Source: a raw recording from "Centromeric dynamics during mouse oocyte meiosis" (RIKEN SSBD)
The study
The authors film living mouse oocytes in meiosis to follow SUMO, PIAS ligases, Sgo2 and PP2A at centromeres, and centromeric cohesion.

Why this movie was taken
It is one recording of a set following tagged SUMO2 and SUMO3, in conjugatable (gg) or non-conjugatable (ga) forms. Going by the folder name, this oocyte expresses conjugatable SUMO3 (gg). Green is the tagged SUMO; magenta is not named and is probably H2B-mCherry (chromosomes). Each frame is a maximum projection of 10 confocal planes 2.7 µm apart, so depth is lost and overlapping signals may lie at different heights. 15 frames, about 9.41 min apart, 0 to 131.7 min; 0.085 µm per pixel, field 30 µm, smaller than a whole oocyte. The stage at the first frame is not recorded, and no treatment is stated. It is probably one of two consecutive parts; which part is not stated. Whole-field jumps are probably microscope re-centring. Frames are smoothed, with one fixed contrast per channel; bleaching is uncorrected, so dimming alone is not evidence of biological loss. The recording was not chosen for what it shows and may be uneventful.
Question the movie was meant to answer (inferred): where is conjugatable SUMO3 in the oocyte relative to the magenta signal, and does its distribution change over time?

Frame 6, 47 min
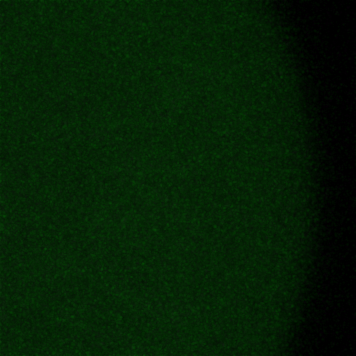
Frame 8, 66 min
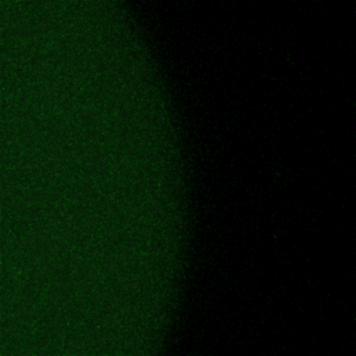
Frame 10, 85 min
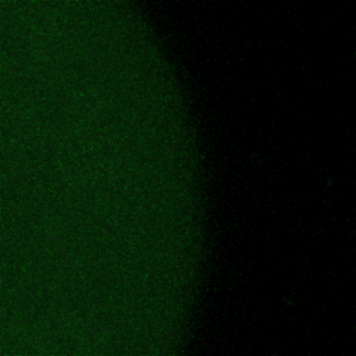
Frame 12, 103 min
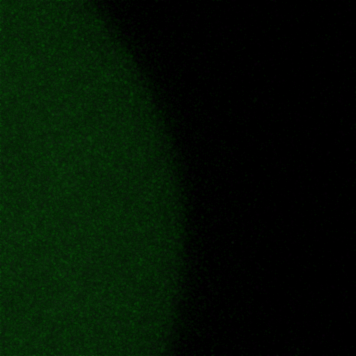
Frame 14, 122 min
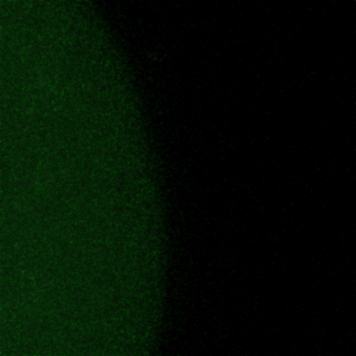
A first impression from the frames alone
Cytoplasmic SUMO3 steps up once and stays up, and the chromatin that returns to view has no SUMO3-rich nucleus. Seen: the nuclear cap still holds concentrated SUMO3 behind a sharp border at 38 min. By the notes' measurement, cytoplasmic SUMO3 is about a fifth higher at 47 min and stays near that level to 122 min. At 132 min faint chromatin lies in SUMO3 no brighter than the surrounding cytoplasm. Inference: the envelope broke down out of view and most of the nuclear SUMO3 was soluble enough to mix through the whole cell within one 9 min interval. The rise matches the notes' dilution estimate, so little of the pool needs to have stayed bound to chromatin. That is notable for a form that can be conjugated. Breakdown itself was not seen, and a changed focal level could add to the step.

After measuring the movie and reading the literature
Nuclear SUMO3 is lost when the nucleus opens
In 3 of 3 mouse oocytes filmed with the nucleus in view, nearly all of the concentrated tagged SUMO3 left the nuclear area within one or two 9-minute frames as the nucleus opened, and a fourth oocyte, whose nucleus was out of view, showed a matching one-step brightening of its cytoplasm.

Two needed tests are missing: raw stacks at matched depth, and a non-conjugatable oocyte filmed through breakdown. A third, whether the cytoplasmic step repeats, came out mixed.

Before a mouse oocyte divides, its large nucleus holds concentrated tagged SUMO3. This movie drifts off the nucleus just before it may have opened, so the first reader inferred breakdown from the cytoplasm.

The observation holds. The nuclear cap at 38 min is sharp and as bright as at 28 min. In the next frame cytoplasmic green is 22% higher, or 14% above the frame before, at every depth from the edge, and it stays raised to 122 min with a further slow climb. Magenta rises equally. At 132 min green over blurred chromatin equals its surroundings, whereas this movie's intact nuclei carried 1.3-1.75 units of extra green per unit of magenta; here it is 0.004. A SUMO-rich nucleus around that chromatin is excluded; weakly bound SUMO3 is not. That frame is at a different height, and its near-edge cytoplasm is back at the old level, so focus alone can move the signal this much.

The siblings show what happens when the nucleus is in view. In 3 of 3, projected nuclear SUMO3 excess falls to 4-5% by the first frame after breakdown. The accompanying cytoplasmic step exceeds all other changes clearly in L17, marginally in L13 and not in L12; the display floor clips much of that cytoplasm. Dilution predicts +1.9 to +3.6 units in the main movie against +3 to +4 seen. I put 78% on spilled nuclear SUMO3 as the main cause, with a focus change the chief rival. What is seen is the loss and the step; that one caused the other here is inference.

Two corrections. Release took one interval in 1 of 3 siblings; in 2 of 3 the nucleus had already dimmed while its outline was visible, consistent with the leaky first phase reported in other oocytes (PMC7028370), but based on one frame each. And a little stays: chromatin and a round, probably nucleolar, body keep SUMO3 in 3 of 3. The chromatin part is gone or nearly so by the end in L12 and L13 but 16% of its first post-breakdown value remains in L17.

Whether this mobility is remarkable for a conjugatable form is untested. Fixed-cell work already reports nuclear SUMO-2/3 moving to chromatin after breakdown (PMC11496499); only the live timing and projected share are added, for tagged SUMO3 in these oocytes. The source paper could not be read. The result is real and largely expected.

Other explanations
1. Focus, z or attenuation change. Frame 15 shows that a height change moves cytoplasmic signal by about as much as the step; both channels rise together; fitted edge radius falls from 36.8 to 29.9 um over frames 6-13, so z may be drifting. Against: same edge radius and similar width at frames 4 and 6, uniform rise with depth, L17's clear step. Main cause 16%; contributor about 40%.
2. New synthesis from injected mRNA: suits the slow climb after breakdown in all four SUMO3gg movies, not a one-frame jump. Cause of the step 4%; of the climb about 60%, untested.
3. Intact SUMO-rich nucleus out of view at 132 min: excluded for the chromatin in view (slope 0.004 against 1.3 or more). Under 2%.
4. Large retained conjugated share: 0 of 3 siblings. Under 3%.

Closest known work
Nearest: PMC11496499 (opened, passages): fixed mouse oocytes, SUMO-2/3 mainly nuclear at GV stage, on chromatin after breakdown. Same: nuclear start, some on chromatin. Differs: endogenous protein, antibody, no released share or timing. Left as new: only a live, tagged-protein estimate of timing and of the projected share left (4-5%, 3 oocytes).
PMC7028370 (opened, passages): starfish oocytes, and other species by citation; the envelope first leaks proteins and dextrans up to about 70 kDa, then ruptures with rapid complete mixing. Same: two-phase release. Differs: species and cargo.
PMC8206635 (opened, passages): review citing SUMO2/3 at centromeres in MI and MII; no release in passages read.
PMC4616058 (opened, passages): SENP3 nuclear at GV stage, near chromosomes after breakdown, affects SUMO-2/3 conjugates; no SUMO3 release in the passages read.

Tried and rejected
Frame 6 loss of the nucleus as breakdown: the field shift explains it. Frame 15 as proof of SUMO-free chromatin: underpowered. Bleed-through as the source of sibling chromatin green: it disappears or falls strongly while magenta stays bright. My first claim that the cytoplasmic step repeats in 3 of 3: withdrawn after comparing it with all other steps. Absolute sibling cytoplasm: 12-73% of cytoplasmic pixels sit at the display floor. Saturation as the cause of the loss: at most 0.4% of nuclear pixels. Frame 5 edge fit: arc too short. Non-conjugatable control: L2 starts with condensed chromosomes.
Projection and display: a maximum projection under-weights the deep nucleus against thin chromatin, so 4-5% is a share of projected signal and probably overstates the amount left; floor clipping hides weak signal. Neither can create the 95% loss. Projection plus a z shift could create part of the main step.

